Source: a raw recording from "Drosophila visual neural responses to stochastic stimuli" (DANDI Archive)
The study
The authors image neurons of the motion-detection circuit in the optic lobe of living fruit flies shown visual stimuli. They alter ion channel expression in single cell types to ask how the timing of inputs to the direction-selective T4 and T5 cells sets the speed tuning of motion detection.

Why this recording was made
It is one of many, from several flies, in a collection that includes Tm3 controls with no manipulation listed. Nobody chose it for what it shows. This female carries RNAi against the calcium channel cacophony in Tm3, an excitatory medulla input to T4. Tm3 axons express GCaMP6f (brighter when calcium rises), imaged by two-photon at 930 nm. One grey panel shows fluorescence. The clip has 195 frames over 59.69 s, each averaging 4 raw frames (about 0.31 s at the stated 13 Hz; the series header's 3 Hz is taken to be an error), so faster changes are blurred. It is an excerpt (raw frames 7603-8382 of 11577), lightly smoothed, with fixed contrast set for this movie alone. Stored frames appear already motion-corrected; black margins or jumps can remain. Stripes or uniform flicker are probably stray stimulus light. Scale, orientation and the stimulus shown are not recorded.

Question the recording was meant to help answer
How does calcium in Tm3 axons change over time during visual stimulation when cacophony is targeted by RNAi, compared with control flies?

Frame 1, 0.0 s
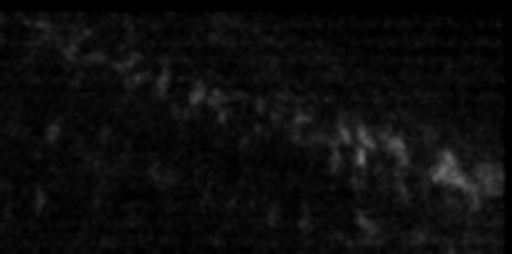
Tm3 neurons carry the brightness-increment (ON) signal through the fly's medulla, and here their axons rest at a low, uneven GCaMP6f level. Known from other work, each visual column has Tm3 cells that depolarize when L1's inhibition is relieved by brightening, and their terminals in the deep medulla release acetylcholine onto T4 dendrites. Depolarization opens presynaptic voltage-gated calcium channels. Cacophony, the pore-forming subunit of the fly's Cav2 channel, is the main one at active zones, so its knockdown should change how much calcium enters and perhaps how quickly it rises and decays. That timing matters because T4 compares inputs with different delays. Knockdown may be incomplete, and other calcium channels could still contribute.

The patches lie in an oblique band with roughly regular gaps, as expected of columnar terminals side by side in one layer; a few fainter spots to one side of it may be axon shafts or arbors in another layer. Terminals toward one end of the band are brightest, with the largest cluster there, while most others barely exceed background. One frame cannot tell whether this reflects higher calcium, more indicator, better focus or an ongoing response, and it says nothing yet about the knockdown.

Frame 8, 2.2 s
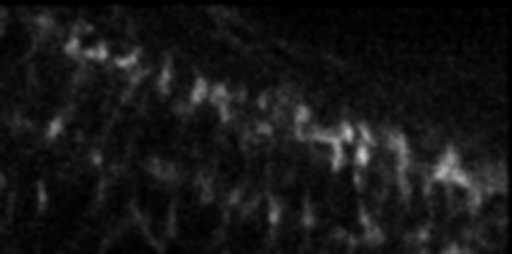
Calcium probably rises across much of the Tm3 array, because terminals along the whole band brighten together. They stay low, or dip slightly, until 0.6 s, climb by 1.2 s and are strongly bright by 1.5 s. Most remain so at 2.2 s, though one small terminal in the brighter group is already fading. A shared input, such as a wide-field brightening, would depolarize many columns at once. Faint stripes in the background weaken abruptly at about 1.2 s; if they are stray stimulus light, the display changed just as the rise began. If this is calcium, knocked-down terminals can still admit it through residual cacophony or other channels; without controls, its size and speed cannot be judged.

Terminals that were faint at the opposite end now stand out, so they were not simply short of indicator. Spots beside the band now resolve into thin processes crossing the layers, supporting axon shafts. Their sharper outlines, with a small sideways shift of the tissue, mean movement into better focus could explain part of the rise.

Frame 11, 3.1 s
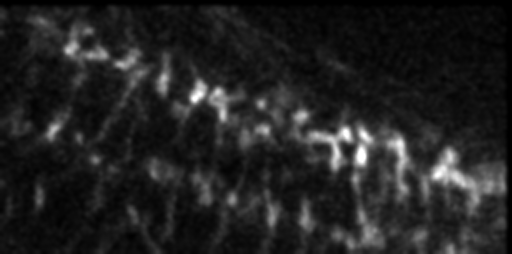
Tm3 terminals stay elevated and the signal climbs again, with no sign of a return to the low opening level. Most of the gain comes at once, by 2.5 s, along nearly the whole band. The array then dips by about 15% at 2.8 s, more in some terminals, and by 3.1 s nearly all of them regain or exceed their 2.5 s level. One compact bouton in the brighter group shows no dip, though it is close to clipping. This fits sustained or repeated excitation of many columns, with calcium entry roughly balancing clearance, and the shared dip hints that the drive itself fluctuates.

Focus remains a rival: the terminals were soft-edged at 2.2 s, then sharpen as they brighten, and thin axons running from them toward the second row of varicosities become traceable. Between 2.5 and 3.1 s, however, the array keeps much the same pattern while its brightness swings, which favours calcium for that part. The bouton that holds steady could differ in calcium entry, or clipping could hide its dip. Nothing here isolates the effect of losing cacophony.

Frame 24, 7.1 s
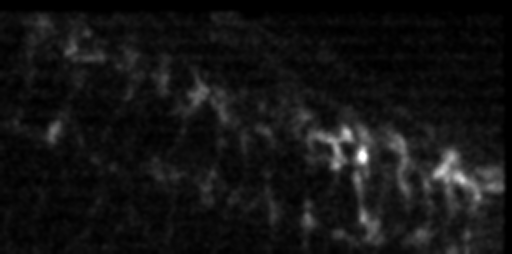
Tm3 terminals hold their raised signal until about 6.5 s, then probably lose much of it together as excitation drops and calcium is cleared. Terminals at the fainter end and the second row of varicosities begin to sag by 6.5 s, and by 7.1 s nearly the whole array is dim. In other work Tm3 responds rather transiently to steady light, so a plateau lasting several seconds would more easily reflect repeated excitation blurred by averaging, or a stable focal position. A darkening could end it: L1 would depolarize and again inhibit Tm3 through glutamate.

The bouton in the brighter group stays bright and its axon traceable, though clipping may hide a loss. Surviving boutons may hold more indicator or more resting calcium.

The pattern resembles the opening state, and the brighter group keeps its sharp outlines, which argues against simple blurring. The background stripes, weak throughout the plateau, begin to strengthen at 6.2 s and have doubled by 6.8 s, slightly ahead of most of the loss. If they are stray stimulus light, a change in the display probably triggered the fall, although a small tissue shift could deepen it. The fall says nothing specific about cacophony.

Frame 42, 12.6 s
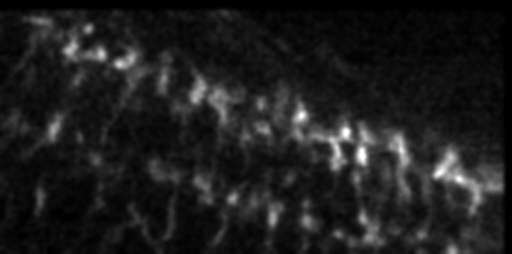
The Tm3 array probably completes its drop to low calcium and is then excited again as a whole. The bright bouton that outlasted its neighbours fades by 8.9 s, so its loss was delayed rather than absent. The array stays low through 11.1 s, far longer than GCaMP6f normally needs to decay, which suggests that excitation itself stayed low.

At 11.4 s the same terminals nearly double in brightness along the entire band, and the second row rises within the same 0.3 s. This first step reaches a little under half of the earlier plateau, and the array climbs further through 12.6 s, so calcium builds up over more than a second. About 5 s separates the first rise from the fall, and the fall from this rise. The background stripes, strong through the trough, weaken again as this rise begins, so a stimulus alternating between two states is a reasonable guess.

Terminals keep their recognizable shapes in the trough, and many brighten at 11.4–11.7 s while still soft-edged, favouring calcium over focus for that first step. By 12.6 s boutons sharpen and thin axons emerge, so movement into the plane may add to the later gain. Either way, strong signals recur despite cacophony RNAi; whether they are reduced or slowed needs controls.

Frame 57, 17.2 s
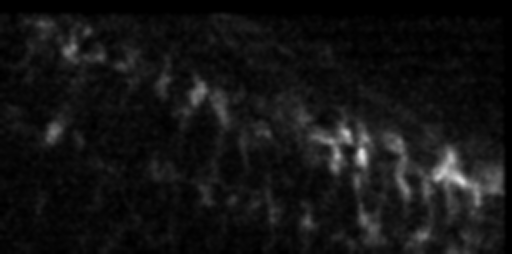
Tm3 terminals stay excited for about five seconds and then lose calcium together, repeating the first cycle. Signal remains high across the band and second row through 16.0 s, drops sharply by 16.6 s, and falls further by 17.2 s. This second bright period lasts about as long as the first, strengthening the guess of a stimulus alternating roughly every 5 s. The background stripes strengthen again by 16.3–16.6 s, as the loss begins, so withdrawal of the drive is the likely cause; darkening would restore inhibition of Tm3.

The plateau is not flat: the whole array loses about a quarter of its signal between 13.8 and 14.5 s and regains it by 15.1 s. Most terminals keep their outlines as they do so, so a fluctuating drive is plausible, although one mid-band bouton spreads at 14.8 s and focus must contribute there.

Calcium is the better explanation for the final fall: at 16.6 s many boutons have dimmed while thin axons beside them remain traceable. Softer outlines at 17.2 s may deepen the loss.

The fainter end and second row again fade before the brighter group. That repeat suggests a lasting difference, perhaps in indicator level, clearance or visual-field position, and does not reveal the knockdown's effect.

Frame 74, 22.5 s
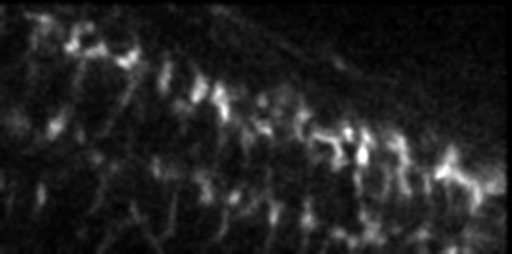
Tm3 terminals keep losing calcium for another three to four seconds, then are re-excited together, completing a third rise. The brighter group fades stepwise from 17.2 s to its lowest level at 20.6 s, while the opposite end is already faint by 18.2 s. The whole band brightens by 21.5 s and is stronger still at 22.5 s. Rises near 1.2, 11.4 and 21.5 s give a cycle of about 10 s, so a shared periodic input is now much likelier than chance movement.

The fall is slower than the first step of the rise. GCaMP6f alone should decay faster than this tail (its off-rate is about 200 ms in fly photoreceptors [PMC5472182]), so residual calcium, slowly deepening inhibition or focal drift probably contributes.

At 21.5 s many terminals brighten while still soft-edged, again favouring calcium for the first step. By 22.5 s the tissue has shifted and crossing axons appear sharply, so focus may inflate the peak. Repeated drive still recruits calcium strongly despite the RNAi, but any slowing by cacophony loss needs controls.

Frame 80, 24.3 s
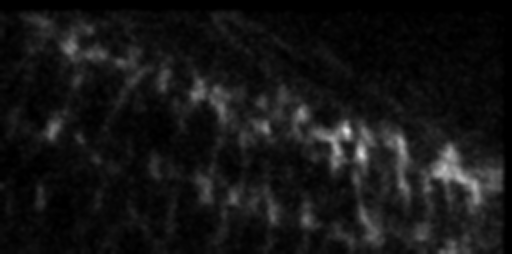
Tm3 terminals lose part of their third response within about two to three seconds of its onset, without returning to the trough. The fainter end and the second row sag first, from 22.8 s. The bouton that looked clipped at 22.5 s dims clearly by 23.4 s, and most of the array is lower by 23.7 s. It partly rebounds at 24.0 s and drops again at 24.3 s, to about two thirds of its 22.5 s level.

The background stripes stay weak throughout, whereas at both earlier falls they strengthened, so the stimulus state that drives the terminals has probably not ended. A drive that fluctuates within the bright period, or adaptation, would fit a shared loss of calcium; GCaMP6f can follow changes on this time scale. Movement also contributes: the tissue shifts, different thin axons come and go, and boutons sharpen as they rebound. At 24.3 s, though, an axon at the fainter end remains traceable beside dim terminals, so some calcium loss is plausible.

The dip does not reveal the effect of cacophony loss.

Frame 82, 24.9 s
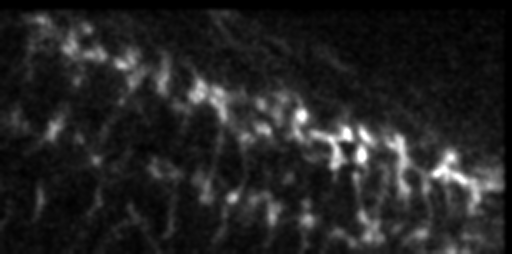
The Tm3 array is still in its third bright period: terminals along the whole band and second row regain signal within 0.6 s, in two steps, raising the array about 1.6-fold, with the brighter group again reaching clipping. The preceding sag therefore interrupted the response rather than ending it, and the background stripes remain weak, as in the rest of the bright period.

A return toward the earlier focal plane explains part of this recovery. The terminal at the brighter end changes from a broad mass to a thin, branched arbor, boutons become compact, and new fine axons emerge while the slanting axon traced at the fainter end grows less distinct. Renewed calcium entry probably adds to the gain, since nearly every terminal brightens in the same two frames, but the two shares cannot be separated here.

A fluctuating input is thus a candidate for the swings inside the bright period. They should not be read as a kinetic effect of cacophony loss.

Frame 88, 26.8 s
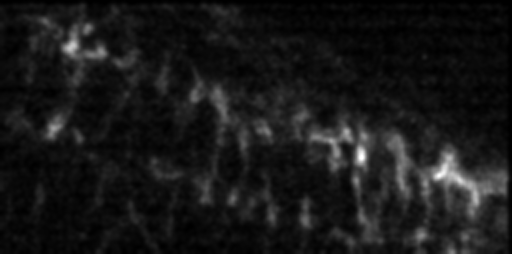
Tm3 terminals stay excited until about 26.2 s, then probably lose calcium across much of the array by 26.8 s as their shared drive falls. A dip at 25.5 s is mostly regained by 26.2 s, so the sustained loss begins only at 26.5 s. Falls near 6.5–7, 16.6 and 26.5 s now recur about every 10 s, as the rises do, and the third bright period again lasted about five seconds. The background stripes strengthen at 26.2 s, one frame before the sustained loss, as expected if a stimulus change triggers it.

Mid-band boutons dim most, while the axon below the persistent bouton and several slanting axons remain traceable, so calcium loss explains this better than a complete loss of focus. Background also drops slightly, but uniform stray light cannot explain such unequal losses.

That bouton again outlasts its neighbours, but this time a cluster at the usually fainter end also persists, so fading from that end first is not a fixed property. Nothing here isolates cacophony's contribution.

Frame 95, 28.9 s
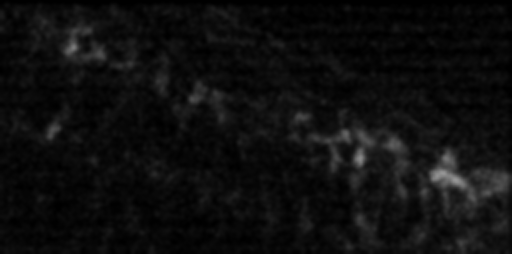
Tm3 terminals keep losing calcium after the third bright period, probably because their excitation stays low while pumps and exchangers clear what entered. The drop is steepest until about 27.7 s, then slows to a shallow decline through 28.9 s, repeating the quick fall and long tail of the second cycle. The persistent bouton is still bright at 27.1 s but clearly dimmer by 27.7 s, and the cluster at the usually fainter end declines with it, so both were delayed rather than spared. The second row almost disappears, perhaps because its processes hold less indicator.

The branched terminal at the brighter end keeps its arms as it dims through 27.7 s, favouring calcium loss for the steep phase. By 28.9 s it is blunter and neighbouring axons are hard to trace, so focus may deepen the tail. A tail recurring across cycles could be slow calcium clearance or gradually waning input; attributing it to cacophony loss would need control terminals.

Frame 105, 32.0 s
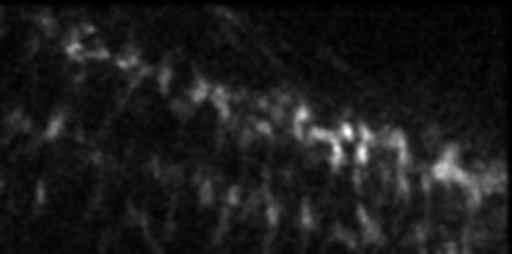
Tm3 terminals bottom out and are then re-excited together, a fourth rise that falls about 10 s after the third, as a periodic drive predicts. The array dims until 30.5 s, but boutons are also blurred there, so part of that minimum, and the slight gain at 31.1 s as outlines return, is probably focus.

The main step is the best evidence yet for real calcium entry: between 31.1 and 31.4 s the cluster in the brighter group keeps nearly the same outlines while its boutons roughly double in brightness. The step covers about half of the way to the plateau seen in earlier cycles, and the array is still climbing at 32.0 s. Channels remaining after the RNAi can therefore load these terminals quickly at first and then more gradually, although any delay shorter than one averaged frame is hidden and controls are needed.

By 32.0 s the second row and the faint mid-band terminals catch up. This lag could mean slower calcium accumulation or less indicator there, but more axons also become traceable, so a shift in plane probably contributes. One upper bouton already dims while its neighbours hold, perhaps for the same reason.

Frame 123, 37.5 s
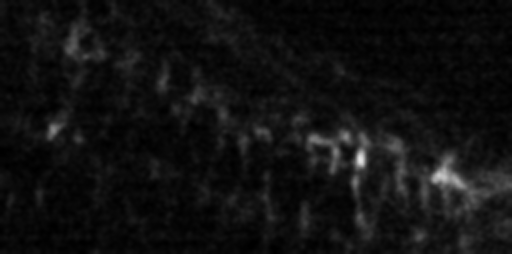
Tm3 terminals hold their fourth response for about five seconds, then lose calcium together, most likely because their shared excitation is withdrawn. This fall comes about 10 s after the previous one, so both edges of the cycle have now been seen four times. The background stripes double at 36.6 s, just before the steep loss.

From 33.8 to 35.7 s the hooked terminal keeps sharp, nearly constant outlines and stays bright. This is good evidence for a sustained response, although the array dips by roughly a fifth at 35.4 s and recovers by 36.3 s, so the drive may fluctuate. Averaging would also hide faster repeated transients, and clipping hides changes in the persistent bouton. Slanting axons that emerge at the fainter end by 33.8 s probably reflect an early shift in plane.

The second row and those slanting axons weaken by 36.6 s, and most of the array drops steeply by 37.5 s. The hooked terminal dims by nearly half without losing its shape, strongly favouring calcium loss over defocus. The persistent bouton again lags, perhaps from higher calcium or more indicator. Control terminals are still needed to assess cacophony's role.

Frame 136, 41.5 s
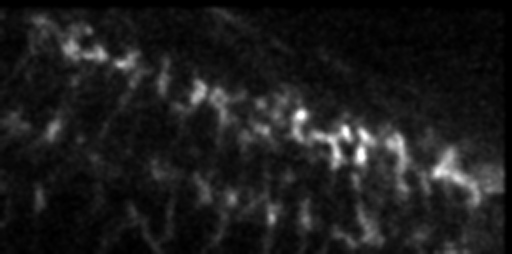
Tm3 terminals finish clearing calcium over about three seconds and are then re-excited together, a fifth rise about 10 s after the fourth. The persistent bouton loses most of its brightness by 38.8 s and joins its neighbours near the floor by 40.3 s, so its lag again only delays the loss. The array is also blurred at 40.3 s, so that minimum is probably exaggerated, and the small gain at 40.9 s, when the tissue shifts and outlines return, is probably mostly focus.

The next step is better evidence of calcium entry: between 40.9 and 41.5 s the branched terminal and the boutons of the brighter group keep recognizable shapes while many brighten severalfold. The second row rises within the same 0.6 s, weakening the idea that it accumulates calcium more slowly, though fine axons emerge there too, so focus adds to its gain. Five recurring rises show that the drive still recruits calcium reliably under cacophony RNAi; whether the responses are smaller or slower than normal needs controls.

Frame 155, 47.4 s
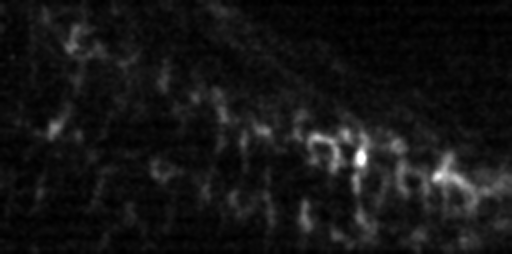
Tm3 terminals hold their fifth response for roughly five seconds, but calcium probably fluctuates across the array before the shared drive falls. Three band-wide dips, at 42.2, 43.1 and 43.7 s, remove about a fifth to a third of the signal each, and two brief peaks between them restore it. Hooked and branched terminals, upper boutons and second row swing together while most outlines stay recognizable. A fluctuating visual drive, entering and being cleared within about a second, explains this better than loss of focus, although the tissue drifts and crossing axons emerge. From 44.0 to 46.2 s the array is steadier and bright.

The loss is under way by 46.5 s and steep by 47.4 s, about 10 s after the previous fall, so both edges of the cycle have now appeared five times. The background stripes stay weak through the brief dips but strengthen by 46.5 s, as they did at earlier falls; if they are stray stimulus light, this loss, unlike the dips, follows the end of the driving stimulus.

By 47.4 s the branched terminal dims while keeping its arms, and the hooked terminal stays crisp while boutons beside it fade much more, favouring calcium loss over defocus. The persistent bouton lags again. Cacophony's contribution still needs controls.

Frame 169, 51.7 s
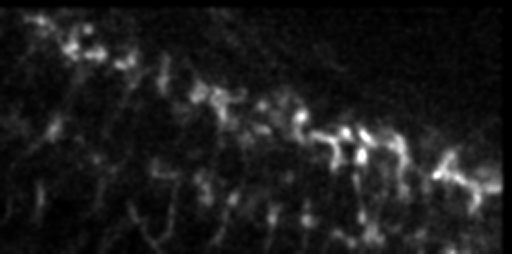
Tm3 terminals finish losing calcium over about three seconds and are then re-excited together, a sixth rise about 10 s after the fifth. The persistent bouton stays bright until 48.0 s, drops clearly by 48.9 s and nears the floor by 51.1 s. The branched terminal blurs into a wedge from 48.0 s, so defocus probably deepens this tail.

Between 51.1 and 51.7 s the band and second row brighten severalfold, and the background stripes weaken as this starts. The persistent bouton and one arm of the hooked terminal brighten in place, as expected of calcium entry through channels left after the RNAi. However, the tissue jumps, the hook's other arm is lost, a bouton appears beside it and new slanting axons emerge, so the plane has changed and the gain is less clean than at 31.4 s.

The tissue also sat slightly displaced in the last few troughs and returned at the rises, so the brain may move in step with the stimulus and the regularity of the cycle alone cannot exclude focus. Across the cycles so far, though, terminals are on average no blurrier in the troughs than in the plateaus, so blur by itself does not account for them.

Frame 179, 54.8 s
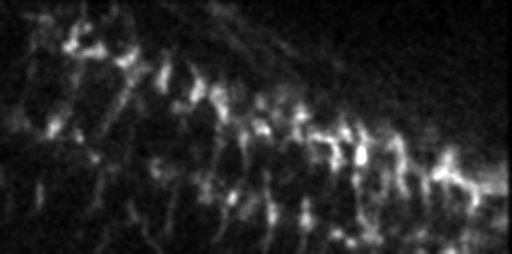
Tm3 terminals hold their sixth response through 54.8 s, about three seconds after it became strong, as expected if the shared excitation still keeps calcium entry roughly level with clearance. The hooked terminal and the persistent bouton are the best evidence, because both keep nearly the same outlines and stay bright throughout, although clipping hides changes in the bouton.

The array nevertheless sags slightly, by about an eighth, to 53.5 s and regains its level by 54.2–54.8 s. The upper bouton next to the hook fades and broadens more, to 53.8 s, then returns to near its earlier brightness at 54.5 s. A modest fluctuation in the shared drive fits the general sag; the bouton's change in shape makes movement out of the plane at least as likely there.

The fainter end and second row dip around 53.2–53.5 s and are brighter by 54.8 s. Slanting axons roughly double there as a curved axon below the second row becomes fragmented, so a shift in plane adds to this late gain, though most terminals of the array rise too. The plateau shows that entry can be sustained or repeatedly renewed despite cacophony RNAi, but not whether it is reduced.

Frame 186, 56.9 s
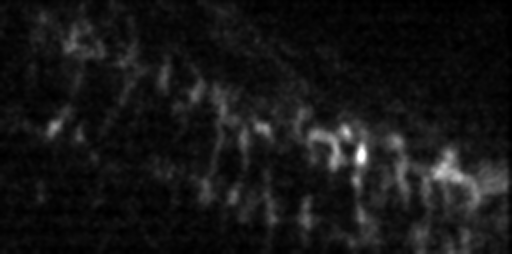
Tm3 terminals hold their sixth response through about 56.3 s, then lose much of their calcium together by 56.9 s, most likely because their shared excitation is withdrawn and clearance outpaces the remaining entry. The fall comes about 10 s after the last, so the bright period again lasted about five seconds. The background stripes strengthen at 56.3 s, while the terminals are still bright, so a stimulus change probably precedes the loss.

The brain shifts slightly back and forth during the plateau, changing fine axons and the hooked terminal's lower tip, yet most boutons stay bright. By 56.9 s the hook has nearly the same outline as at 56.3 s but has lost roughly half of its response, and a mid-band axon remains traceable below fading boutons. This strongly favours calcium loss over defocus.

Loss is uneven: the upper bouton beside the hook keeps only about a quarter of its response and the second row falls by roughly half, while the persistent bouton still lags, though clipping may hide its decline. One bouton toward the fainter end also holds out, so lingering signal is not confined to the brighter group. Whether cacophony loss shapes this decay needs controls.

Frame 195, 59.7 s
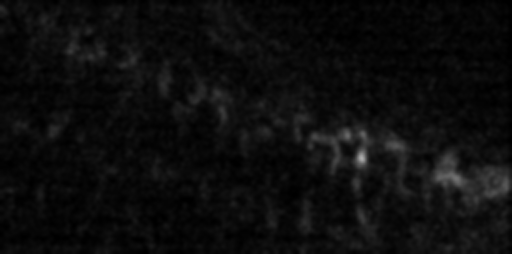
Tm3 terminals clear most of the calcium from their sixth response over about two seconds, as expected if excitation stays low while pumps and exchangers outpace entry. The brighter group holds until 57.2 s, then drops sharply by 57.8 s and declines more slowly, repeating the quick fall and long tail. The persistent bouton fades from 57.8 s and the holdout toward the fainter end from about 58.5 s, so both losses were again delayed rather than absent.

Blurring exaggerates the low at 59.1 s. By 59.7 s the hooked terminal is crisp again yet far dimmer than at 56.9 s, strong evidence that the low state is not just defocus. The persistent bouton's small late gain comes with this sharpening while the branched terminal dims, so it is probably not a seventh rise.

Across six cycles, Tm3 terminals load and clear calcium repeatedly despite cacophony RNAi, with no obvious rundown. Whether the knockdown weakens or slows these responses cannot be judged without the Tm3 controls and the stimulus record.

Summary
Tm3 neurons carry brightness-increment signals through the medulla. Known from other work, brightening relieves L1's inhibition, Tm3 depolarizes, presynaptic calcium channels open, and acetylcholine reaches T4; GABAergic inhibition also helps shape this ON response [PMC6845231]. Here GCaMP6f reports calcium in an array of Tm3 axons and terminals carrying RNAi against cacophony.

The terminals start low (0.0 s) and are excited together six times, with rises near 1.2, 11.4, 21.5, 31.4, 41.5 and 51.7 s. Each response lasts about five seconds, then falls across the array near 7, 16.6, 26.5, 37, 47 and 57 s. The drop is usually quick at first, followed by a tail of a few seconds as clearance outpaces entry; most of the array is dim again by 59.7 s. Faint background stripes, probably stray stimulus light, weaken as each rise begins and strengthen with or slightly before each fall, so a visual stimulus alternating about every 5 s most likely drives the cycle. Within the bright periods the whole array also fluctuates (14.5, 24.3, 42.2–43.7 s) while the stripes stay weak, which suggests an unsteady drive, such as flicker, rather than the end of the stimulus. Movement through focus changes apparent brightness, but terminals that rise or fall with stable outlines, notably at 31.1–31.4 and 56.3–56.9 s, support real calcium changes.

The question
Partly. In this knockdown fly, the first calcium step takes about one or two averaged frames and in most cycles reaches half or less of the plateau (11.4, 31.4 s); the array then climbs for another one to two seconds, stays raised with fluctuations until about five seconds after onset, and falls quickly with a slower tail (26.2–28.9, 56.3–59.7 s). This repeats six times without obvious rundown. Cacophony RNAi therefore does not abolish calcium signals; incomplete knockdown or other channels could supply them.

The comparison with controls remains open. In other clips of the same dataset, two further knockdown flies show the same 10-s cycle with responses lasting several seconds. One control does too, with a rise of similar speed and somewhat more jagged responses; the other two controls show no clear response locked to such a cycle. Among so few flies, with different planes and an unrecorded stimulus, this cannot be assigned to cacophony. Averaging to 0.31 s hides smaller delays, clipping hides peaks, and focus shifts distort amplitudes and tails.

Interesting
1. One bouton in the brighter group repeatedly outlasts its neighbours (26.8, 47.4 s), and still leads them well after it has left clipping, about 1.5 s into most falls. It may admit more calcium, clear it more slowly or hold more indicator. The lag is likely real, its cause uncertain. Unclipped imaging with a calcium-insensitive red marker would test this.

2. Responses last for seconds, although Tm3 is reported to be rather transient to steady light. The shared dips about a second apart (42.2–43.7 s) suggest that the stimulus itself keeps changing, so the plateau may be a blurred train of responses; altered adaptation in the knockdown is an alternative. Confidence is moderate for the fluctuating drive and low for any effect of the RNAi. Faster imaging of steps and flicker in knockdown and control flies, alongside voltage imaging, would separate these.

3. Decay often has a fast phase and a tail longer than GCaMP6f alone should give (off-rate about 200 ms [PMC5472182]). Residual calcium or waning input could produce it, though defocus deepens it. The two other knockdown flies lose most of their signal within about a second, so the long tail is not a constant result of the knockdown. Confidence is low to moderate. Volumetric imaging with motion tracking, paired with voltage recording, would show whether calcium outlasts depolarization.

